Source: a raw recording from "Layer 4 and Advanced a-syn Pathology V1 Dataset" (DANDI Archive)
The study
Alpha-synuclein preformed fibrils, which seed Lewy-like aggregates, were injected into mouse primary visual cortex (V1), and neuronal calcium was imaged there in vivo months later. The layer 4 part uses Scnn1a-Cre:GCaMP8s mice at 3-6 months after injection; another part uses older Thy1-jRGECO1a mice.

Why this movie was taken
It is one of many recordings collected to follow V1 activity over time after injection. It shows live mouse 1805 at 4 months, in a visual stimulation run labelled DG (read as drifting gratings). Stimulus times are not stored, and the file does not say whether this mouse got fibrils or was a control. Two-photon imaging of GCaMP8s, mainly in layer 4 excitatory neurons; it brightens when they fire and does not label aggregates. Left: fluorescence at fixed contrast. Right: same field, dF/F above each pixel's 30th percentile, black 0% to white +81%; fine speckle is noise, embossed edges are tissue motion. Raw rate 10 Hz, 4 frames averaged, so 0.4 s per frame; 150 frames, 0-59.6 s, an excerpt (raw frames 332-931 of 1500). Frames rigidly aligned and smoothed; bleaching not corrected. Scale not recorded; the picture may be rotated or mirrored.

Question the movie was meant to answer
Which cells change in fluorescence during the run, when, and are any changes shared between cells or with the surrounding tissue?

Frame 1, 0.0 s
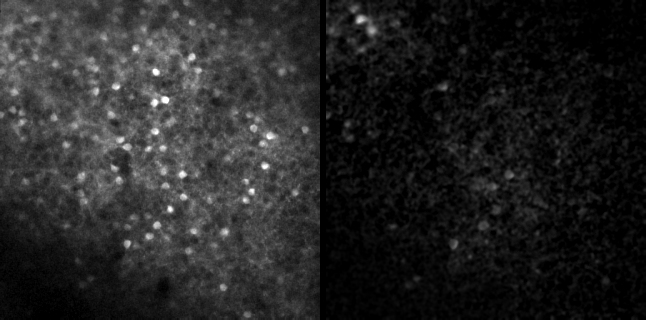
Layer 4 excitatory neurons are V1's main thalamic input stage: axons from the visual thalamus and neighbouring cortical cells drive them, local inhibition restrains them, and they pass the signal largely to layer 2/3. When they spike, calcium enters through voltage-gated channels and binds GCaMP8s, whose fluorescence rises quickly and decays more slowly, so at 0.4 s per frame a burst appears as one event. Here labelled somata sit in a diffuse neuropil of dendrites and axons, with dark gaps that are probably blood vessels or unlabelled cells. In other work, drifting gratings drive cells according to orientation and direction. The run can show whether these cells fire separately or together; seeded alpha-synuclein might alter that, but this animal's treatment is unknown and aggregates are unseen.

At the start the population is mostly quiet. Only a compact group of somata at one edge of the field is clearly above baseline, with a faint haze around it that may be active neuropil, while a few scattered cells, including several in the close-up, are weakly raised. Many of the brightest somata show almost no dF/F, so their brightness probably reflects indicator level or resting calcium rather than a current burst. Without stimulus times, the active group cannot be called visually evoked.

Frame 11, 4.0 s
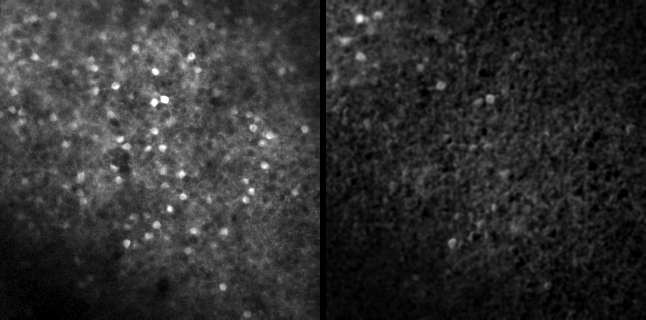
Layer 4 cells fire in brief, staggered bursts rather than together. A neuron near the middle of the field peaks around 2.0 s and fades. In the bright adjacent pair, both near baseline at the start, one soma is clearly up at 2.0 s, peaks at 2.4 s and is well down by 3.6 s, while its neighbour brightens only from about 3.2 s and is strongest at 4.0 s. A cell between this pair and the edge group climbs from about 0.8 s, is strongest at 1.6-2.8 s, then fades. Such rises and falls fit short spike bursts followed by calcium clearance. The offset within the pair suggests separate drive, perhaps different tuning, though spontaneous firing is equally possible and nothing here shows a connection between them.

The edge group stays active throughout, but its members take turns, with another soma there brightening by 4.0 s, so local input is probably sustained. At 1.2 s and again at 4.0 s the neuropil rises by more than a tenth across the field while most somata stay quiet. Subthreshold input to dendrites and axons could do this, although the embossed texture at 4.0 s shows slight tissue motion as well.

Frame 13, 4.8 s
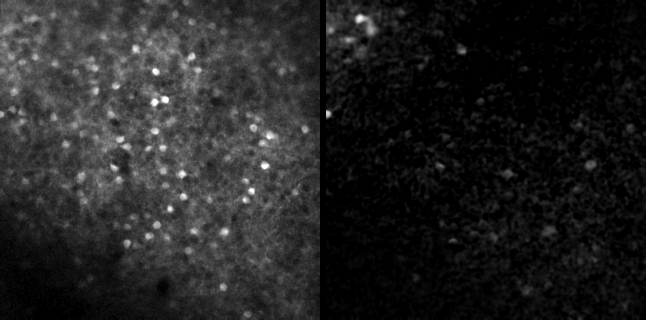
Activity passes to different layer 4 cells while the earlier bursts die away. The later-firing member of the bright pair falls almost to baseline by 4.8 s. So does a second cell just outside the pair, which had climbed modestly to 4.0 s, while the cell between the pair and the edge group simply completes its longer decline. These losses within 0.8 s fit calcium clearance after spiking stops. Meanwhile a previously quiet soma in the upper field rises at 4.0 s, peaks at 4.4 s and is already weaker at 4.8 s, probably after a short burst. Two somata on the far side of the field are modestly raised at 4.8 s. Another soma jumps up at the field margin while the tissue barely shifts, so a real burst is more likely than a cell moving into view.

The edge group remains the most persistently active, and a neighbouring soma joins its brightest member. The diffuse neuropil rise is halved by 4.4 s, lingers on the far side and is nearly gone by 4.8 s, as a brief shared input would be.

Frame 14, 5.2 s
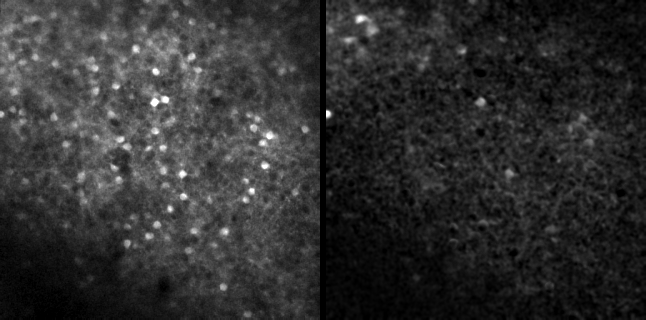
One neuron of the bright adjacent pair becomes active again while its partner stays near baseline, so the two are still driven separately. The active soma was only faintly raised at 4.8 s and is among the brightest in the central field by 5.2 s, probably because a new spike burst let calcium in faster than the cell could clear it. The margin soma, which appeared at 4.8 s, is brighter still and near the display limit, so it is probably still spiking. Another bright soma nearer the middle stays modestly active. The upper-field neuron that peaked at 4.4 s holds steady above its surroundings, and one of the two modestly raised somata on the far side has partly subsided. The edge group is about as active as at 4.8 s.

The neuropil signal rises by about a tenth across much of the field, yet several bright somata stay at or below baseline and stand out as dark spots. This argues against widespread somatic firing and fits input reaching dendrites and axons without making most cells spike. The tissue hardly shifts between these frames, so a focus change is the less likely cause.

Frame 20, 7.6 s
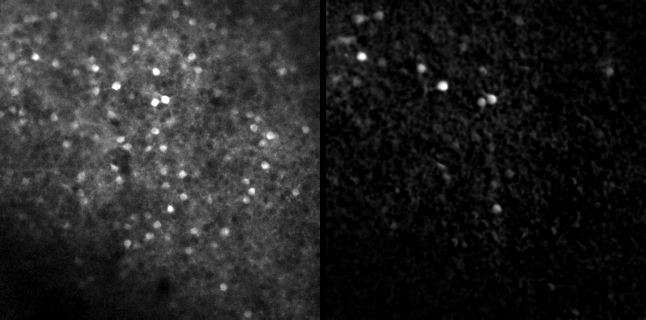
A small set of layer 4 neurons between the edge group and the bright pair now fires in overlapping, staggered episodes, the strongest such activity so far. A soma just beyond the edge group appears at 6.0 s, peaks near 6.8-7.2 s and stays bright. Closer to the pair, one cell peaks around 6.4-6.8 s and is falling by 7.6 s, while its neighbour climbs modestly from 6.0 s and then steeply after 6.8 s, reaching its brightest at 7.6 s. That climb probably reflects repeated spikes adding calcium faster than it is cleared.

Both pair members are now active together, which qualifies the earlier view of separate drive. They jump together at 6.0 s while the neuropil barely changes, so common input is plausible for that moment. They then part: one slowly declines from 6.0 s, while the other dips and has a second, larger peak at 7.2 s. The original edge cells weaken, and a lower soma brightens by 7.6 s.

The neuropil signal drops at 7.6 s, probably because shared input eases, yet these somata stay bright, so their rises are not just background.

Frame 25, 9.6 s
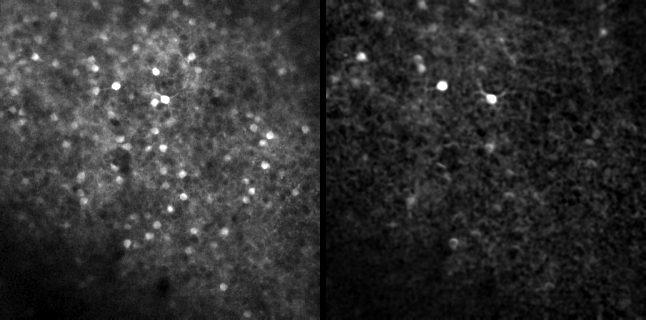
One neuron of the bright pair fires a strong new burst after the local activity had been subsiding. Both members fade together from 7.6 to 9.2 s, then one jumps to its brightest within 0.4 s at 9.6 s while its partner sinks into the background, so any shared input does not keep them in step. Thin processes brighten with the active soma, probably proximal dendrites carrying calcium from back-propagating spikes or synaptic drive. The slowly climbing cell nearby stays bright throughout, which suggests continued firing, although its signal is near the display limit and may hide fluctuations.

Elsewhere, bursts remain brief: two separate far-side somata are strongest around 8.4 s and fade by 9.2 s, while the lower soma declines into the background.

The neuropil stays low through 9.2 s and rises by about a sixth across the whole field at 9.6 s with the new burst. The tissue hardly moves at that step, so a shared input that makes few cells spike is a better explanation than refocusing, although most somata do not join.

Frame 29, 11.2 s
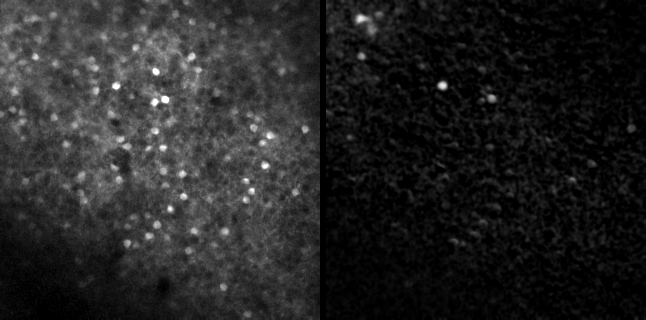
The burst that began at 9.6 s now winds down as calcium is cleared, and firing shifts back to the field edge. The active member of the bright pair stays near the display limit through 10.4 s and then falls to a modest level by 11.2 s. Its processes fade into the background by about 10.4 s, before the soma, perhaps because thin dendrites clear calcium faster, though their weaker signal also disappears sooner and the saturated soma could hide an earlier decline. The slowly climbing cell holds until 10.4 s and then dims, as does the soma just beyond the edge group, so their firing has probably slowed.

As these cells fade, the brightest member of the original edge group rises abruptly at 10.8 s and stays active. A far-side soma flares at 10.8 s and weakens within 0.4 s.

The neuropil peaks at 10.0 s, when two central somata are modestly raised, then falls stepwise to a low level by 11.2 s. A rise and fall spread over more than a second, with little tissue displacement, favours a brief shared input, although embossing at 10.4-10.8 s shows some motion.

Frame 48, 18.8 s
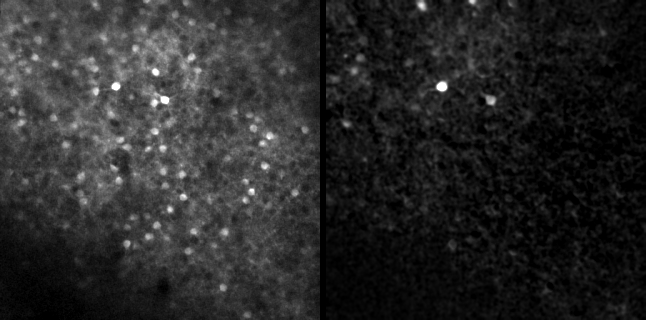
One layer 4 neuron, the slow climber near the bright pair, now dominates: after dimming to 11.6 s it jumps back to the display limit at 12.0 s, dips around 13.6-14.0 s, and then stays there to 18.8 s. GCaMP8s normally decays much faster, so repeated spiking is likely, though impaired calcium handling could also prolong the signal. Its bright pair neighbour instead acts intermittently: nearly silent around 12.4-13.6 s, modestly active at 15.2-16.4 s, weak at 17.6 s and strong again at 18.8 s.

Elsewhere, a different lower soma flares at 12.0-12.4 s and has mostly faded by 13.6 s. The original edge cluster subsides as a soma beside it, two at the adjoining margin and, by 17.6 s, another along the edge become active.

The neuropil falls in steps across the field to 13.6 s and returns by 14.4 s with almost no tissue displacement, so waning and renewed shared input fits better than a focus change. Its rises at 16.4 and 18.8 s are stronger on the active side, making extra local input plausible, but not proven.

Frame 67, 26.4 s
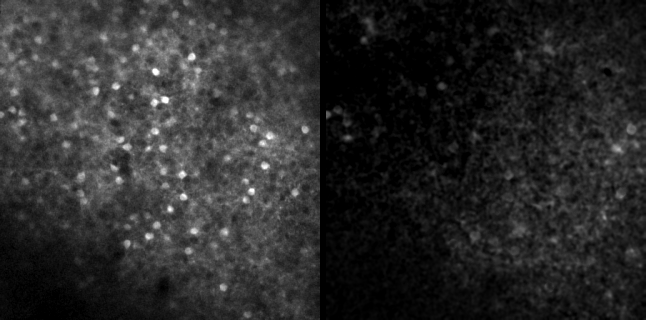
The long firing episode on the originally active side ends with a shared burst, and activity then appears on the far side. The slow climber stays at the display limit through 23.2 s, drops clearly at 24.0 s and is low by 26.4 s. Its signal roughly halves in 0.8 s once it starts to fall, so repeated spiking explains its long signal better than the impaired handling raised earlier. Its bright pair neighbour has faded by 22.0 s, then bursts strongly at 23.2-23.6 s and loses most of its signal by 24.4 s. An edge soma appears at 21.2 s and reaches the display limit at 22.8-23.6 s. These three cells peak together as the neuropil rises at 22.8 s and decline together as it falls by 24.4 s, so a shared input that starts and stops is likely.

On the far side, a soma with a short process is briefly raised at 23.6-24.0 s and another farther out at 24.0 s. After nearly two quiet seconds, several different somata there are moderately raised at 26.4 s within a broad neuropil rise that leaves the original side lower. The tissue hardly moves at this step, so input reaching the far side, perhaps with a new stimulus, is more likely than a focus shift.

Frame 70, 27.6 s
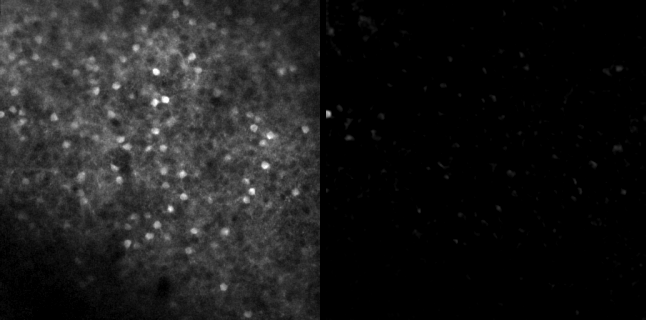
Firing on the far side remains sparse and brief, and the broader rise there does not develop into a sustained population response. One far-side soma that was raised at 26.4 s stays recognisable through 27.2 s and is only weakly raised by 27.6 s, which fits a small burst followed by calcium clearance. Another, farther along that side, brightens abruptly at 26.8 s, is weaker at 27.2 s and almost gone by 27.6 s. This could be a short burst, but it coincides with tissue motion, which also turns several neighbouring somata into half-bright crescents.

The neuropil signal then falls across almost the whole field between 27.2 and 27.6 s, back to about the low level held from 24.4 to 26.0 s. The tissue does shift sideways at this step, but the silent cells keep the same pattern as before the rise, so an end to shared input explains the fall better than a lasting change of focus. A soma at the original active margin stays bright through this drop, so it probably keeps firing, although its position at the border makes it sensitive to tissue shift.

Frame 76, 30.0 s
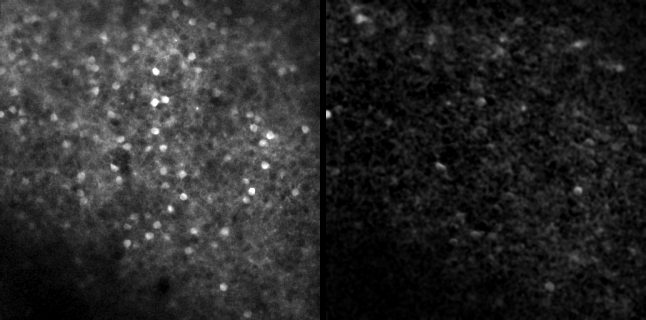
A few scattered layer 4 neurons fire almost together after about a second of quiet, as the surrounding neuropil signal also returns. The field stays near or below baseline until 28.4 s. From 28.8 to 29.2 s, the earlier-firing member of the bright pair, a soma at the far margin and another in the lower field brighten and stand well above their surroundings, while the pair partner stays dark. By 30.0 s the pair member and the margin soma have weakened, as expected for short bursts followed by calcium clearance, but the lower soma holds. The brightest cell of the original edge group also becomes active again by 29.6 s. Another far-side soma dips at 29.6 s but is bright again at 30.0 s, probably through renewed firing or slight movement.

The neuropil rise lasts over 1 s, coincides with these bursts and begins while the tissue is almost still, so shared input, perhaps stimulus-driven, is the better explanation. Motion texture at 29.6 s affects outlines more than this overall level. The original-margin soma stays bright throughout, consistent with prolonged firing.

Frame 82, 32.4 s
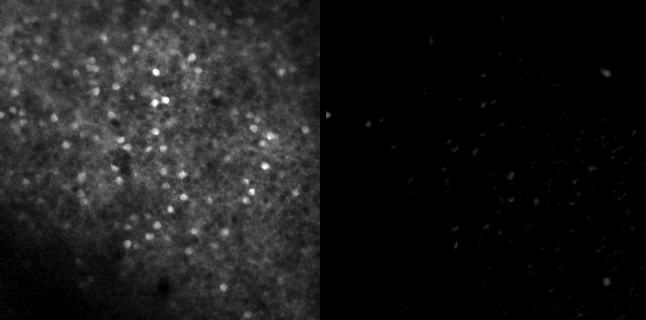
The two neurons of the bright pair now fire in succession rather than together. The one already raised at 30.0 s strengthens at 30.4 s and is still bright at 30.8 s, when its partner is at baseline. By 31.2 s the first is fading and the partner has brightened, and by 32.0 s both are near baseline. A second burst in a separate cell fits this handover; a shared input with different response delays is possible, but motion at 31.6 s blurs the partner's decline. Another soma on the originally active side peaks around 30.8 s and fades over the next second, probably as calcium is cleared. A far-side soma is briefly bright at 31.6 s, in the frame most affected by motion.

The neuropil signal declines in steps from 31.2 s and is almost absent by 32.4 s. Motion disturbs the cells' outlines at 31.6 s, but a fall that starts earlier and runs over more than a second suggests that the shared input is ending. The original-margin soma declines over the same time, so its long episode is probably ending. A far-side soma and one lower down stay modestly raised through the drop, probably from sparse local firing.

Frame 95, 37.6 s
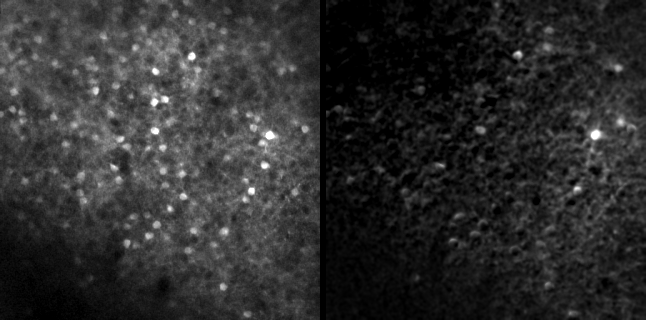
Several layer 4 neurons on the far side begin firing within about a second of each other after a mostly quiet stretch. From 32.4 to 36.0 s the population stays near baseline, apart from the lower soma, modestly raised again at 34.0-35.2 s, and a neuropil rise that starts weakly on its side at 34.0 s, widens at 34.8 s and is gone by 35.6 s. That rise fades toward the original side and the tissue hardly moves, so local input without much spiking is a likely cause. A soma in the upper field starts to brighten at 36.0 s. By 36.8 s, before the neuropil rises broadly, at least three far-side somata are raised, so their activity is not just background.

By 37.6 s they diverge: one reaches the display limit, with a thin process visible below it, probably a calcium-filled dendrite; one stays active; and the soma between them falls to or below baseline. The broad neuropil rise begins at 37.2 s, strongest on the far side, with no measurable tissue shift. Shared input, perhaps from a stimulus, could therefore recruit these neighbours, with tuning and inhibition setting how long each fires. Motion texture at 37.6 s makes the dark somata less certain.

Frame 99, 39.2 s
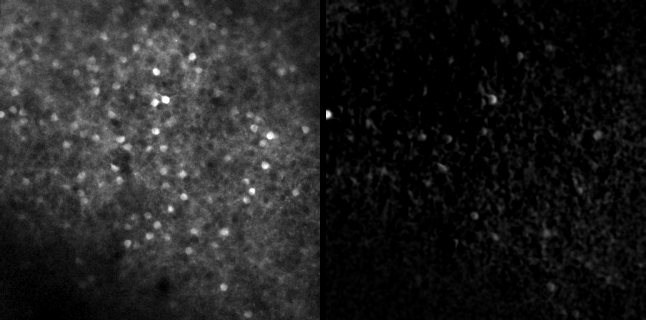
The far-side firing episode ends and the neurons clear their calcium. The strongest soma is still near the display limit at 38.0 s, then drops clearly by 38.4 s and is only weakly raised by 39.2 s. Its thin process is already hard to distinguish at 38.0 s, again before the soma. The upper soma and the other far-side cells fade more gradually over the same second. The soma between them, dark at 37.6 s, is faintly raised at 38.4 s, so its earlier loss was probably partly motion rather than inhibition.

As these cells quieten, the original-margin soma begins a new episode: it is clearly raised by 38.0 s, near the display limit by 38.8 s and stays high, so it probably keeps spiking, although tissue shift at the border could contribute. One member of the bright pair, the one that burst at 9.6 s, also brightens from 38.8 s and clearly outshines its partner by 39.2 s, which suggests a new burst despite its motion-distorted outline.

The neuropil signal declines stepwise from 38.4 s and is low by 39.2 s, as if shared input is ending. Motion texture returns in that last frame, but the fall was already under way.

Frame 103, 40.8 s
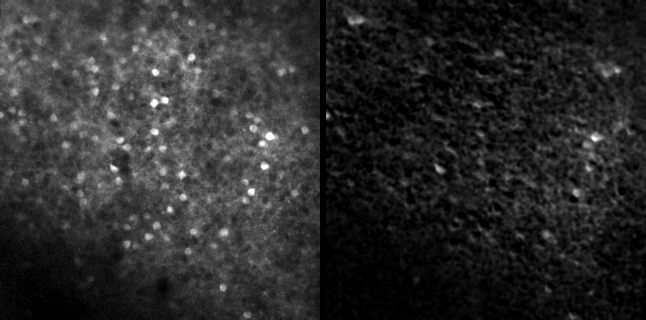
Several neighbouring layer 4 neurons on the far side are recruited together after a near-silent moment, led by the neuron that dominated at 37.6 s. At 39.6 s almost the whole field is at baseline, with only a few somata weakly raised. The neuropil signal then returns at 40.0 s, before most somata rise. By 40.4 s three adjacent far-side somata and a small group above them are raised, and several are brighter at 40.8 s. This order fits synaptic input reaching dendrites before it triggers spiking, perhaps from a stimulus. The neuropil rises evenly while silent somata gain no contrast, so refocusing is a weaker explanation. The 40.4 s rises precede the strongest motion texture, so they probably include real firing. The 40.8 s increases are less certain, because dark crescents beside some somata and a bright rim near the central dark gap suggest displacement.

The margin soma stays high through 40.4 s and declines by 40.8 s, so its firing may be ending, although border shift could contribute. The bright pair member is almost at baseline by 39.6 s, so its burst was brief.

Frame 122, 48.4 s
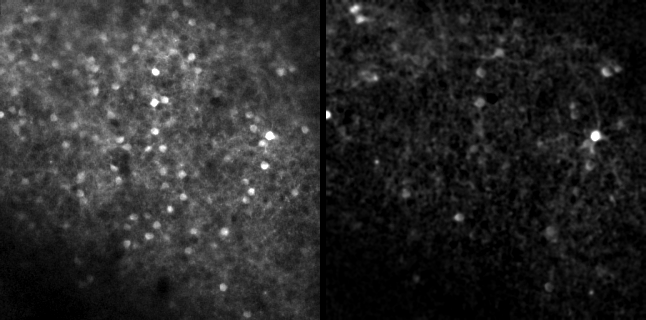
Layer 4 firing moves from the far side to a central group and back to one strongly active far-side neuron. That neuron and its neighbours stay raised to about 42.0 s and fade over the next 1-2 s, even as the neuropil dips. At 43.2 s one bright pair member and the cell between the pair and the edge group are active, and at 44.0-44.4 s the former slow climber joins for a short burst. By 44.8 s these are fading, while a soma near the central dark gap reaches the display limit with curved processes, probably calcium-filled proximal dendrites, and its neighbour joins it. Both are only modestly raised by 46.0-46.4 s, as expected from calcium clearance after a strong burst.

The far-side neuron, the same one that dominated at 37.6 s, jumps to the display limit at 45.6 s, holds there to 46.8 s, sags by 48.0 s and returns to the limit at 48.4 s with processes visible, so it probably fires in renewed bouts. The margin soma is also active again, and the original edge group brightens by 48.0-48.4 s. At 48.4 s the other pair member is modestly raised while its partner is dark, again showing separate firing.

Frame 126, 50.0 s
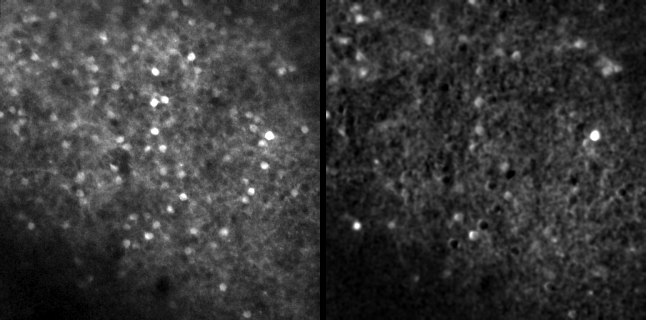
The far-side neuron keeps its soma full of calcium while its processes empty. The soma stays at the display limit through 50.0 s, but the processes seen at 48.4 s are faint at 48.8 s and nearly gone by 49.2 s. Firing may have slowed, with thin dendrites clearing calcium first and saturation hiding any decline in the soma. A small focus shift could also remove the processes. The pair member that was raised at 48.4 s remains modestly active throughout while its partner stays at or below baseline until the final frame, so their separation persists. The original edge group also stays active.

A lower soma rises from 49.2 s and is brightest at 50.0 s. Another in the dim corner is barely visible at 49.6 s, then bright. Both are probably new bursts, although embossing and dark crescents beside somata at 50.0 s show displacement that could distort them. The neuropil climbs from 49.2 s to a high level by 50.0 s. The gradual climb begins before the displacement, which makes shared input plausible. The margin soma weakens meanwhile, from calcium clearance or border shift.

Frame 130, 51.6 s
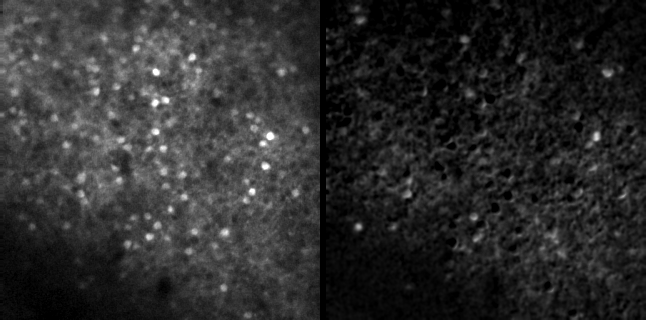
Several layer 4 neurons reach the end of a shared active phase and begin to clear their calcium, but not all at the same rate. The lower soma that was rising at 50.0 s is at the display limit at 50.4 s, modest by 51.2 s and nearly lost by 51.6 s. The corner soma declines slowly and is still raised at 51.6 s. Both are clear at 50.4 s, when motion texture is slight, so real firing is now more likely than displacement. At the same moment a small soma near the dim corner shows branching processes, probably dendrites carrying calcium from spikes or synaptic input. They blur within 0.4 s, while a soma just below persists.

The far-side neuron drops from the limit at 50.8 s but is still far above baseline, nearly 60%, at 51.6 s, so its firing has probably slowed rather than stopped. The active pair member peaks at 50.4 s, then is lost amid motion.

The neuropil is evenly raised at 50.4 s, to its highest level so far, before falling stepwise over more than a second. The tissue jitters back and forth meanwhile while the signal only declines, so shared input ending fits better than motion, which mainly darkens displaced somata at 50.8 and 51.6 s.

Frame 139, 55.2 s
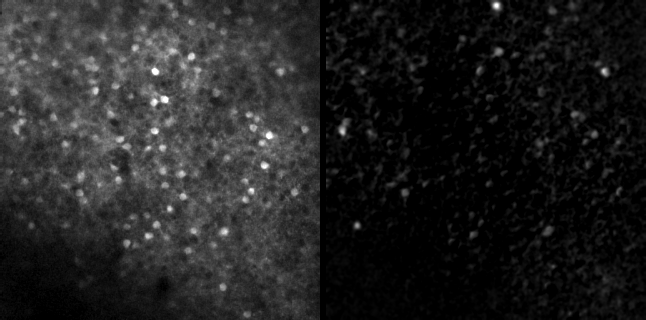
A few layer 4 neurons begin longer firing episodes while the long-active far-side neuron finally quietens. That neuron stays moderately high to 53.6 s, then fades to a low level by 55.2 s, ending about ten seconds of activity. A soma at one margin, weak at 51.6 s, is bright by 52.8 s and stays high to 55.2 s, outlasting a single short burst, so it probably keeps spiking. A soma at the adjoining border is modestly and steadily raised until 54.0 s, jumps at 54.4 s and remains raised at 55.2 s. Both persist when the neuropil and motion texture are low, which favours real firing over border shift. The soma just outside the dim corner also stays active throughout.

Several neighbouring cells inward from the border soma brighten around 53.2-54.0 s and fade by 55.2 s. At 54.4 s another soma shows a thin process, probably a calcium-filled dendrite, which is lost by 55.2 s while its soma stays modestly raised.

The neuropil rises broadly at 54.4 s, then almost vanishes. Brief shared input could recruit these cells, but the tissue moves strongly from 53.6 to 54.8 s, so this rise is less secure than those in stiller frames.

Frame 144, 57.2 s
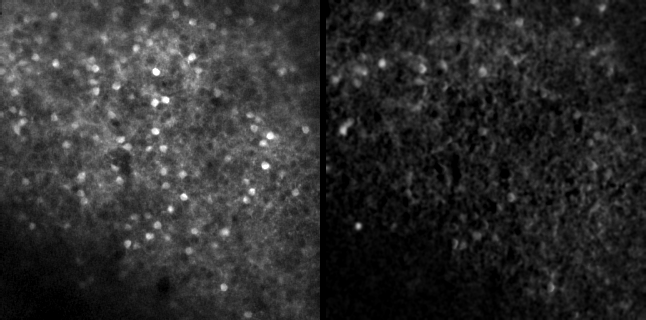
Firing passes to a band of neighbouring layer 4 neurons in the upper field. One of the brightest somata there, only weakly raised at 55.2 s, jumps at 55.6 s, stays strong through 56.0-56.4 s and then fades slowly. Several cells along the same band follow from 56.4 s, and one of them is brightest only at 57.2 s, so they are recruited in sequence. A forked process nearby appears at 56.4 s and is clear by 56.8 s, probably a dendrite carrying calcium from synaptic input or spikes.

The neuropil rises broadly at 56.0 s with little motion texture, then stays stronger around this band at 56.8 s while it falls slightly elsewhere. Neither a focus change nor a uniform brightness change would pick out one band in this way, so shared local input, perhaps stimulus-driven, is the best explanation. Motion texture returns by 57.2 s.

One border soma fades within about a second from 55.6 s and another more slowly, as expected from calcium clearance, perhaps with some continued firing in the second. Another border soma and the one near the dim corner remain active, so they probably keep spiking.

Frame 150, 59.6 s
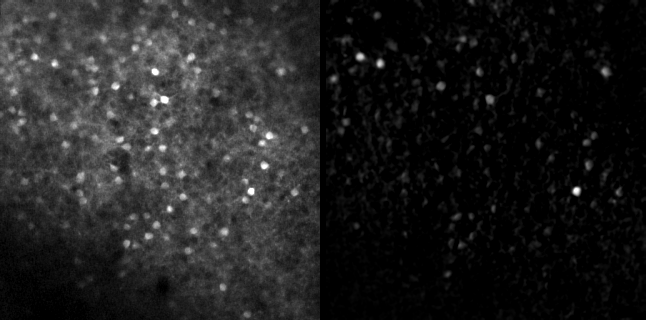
A new set of layer 4 neurons fires in overlapping bursts while the upper band is slow to fade. One soma below starts early, flashing with radiating processes, probably dendrites, at 57.6 s and fading by 58.0 s. A soma at the originally active side brightens at 58.0 s and stays high. One bright pair member joins at 58.4 s without a matching rise in its partner. Instead, the former slow climber nearby rises with it and peaks at 58.8 s, so the pair member again keeps company with that more distant cell. At 58.8 s a far-side soma jumps from weak to the display limit while several neighbours rise moderately, so shared drive is plausible, with one cell responding most strongly. The dim-corner soma declines as its long episode ends, and the upper somata subside after 58.8 s.

The neuropil rises broadly at 58.4-58.8 s, then falls and almost vanishes by 59.6 s, probably as shared input ends. The pair soma shows a different process at 59.6 s than at 59.2 s, so the tissue has also shifted slightly. The far-side soma remains bright, so its burst is secure. The run thus ends with sparse, staggered firing and occasional local grouping; its link to the gratings or to pathology stays unknown.

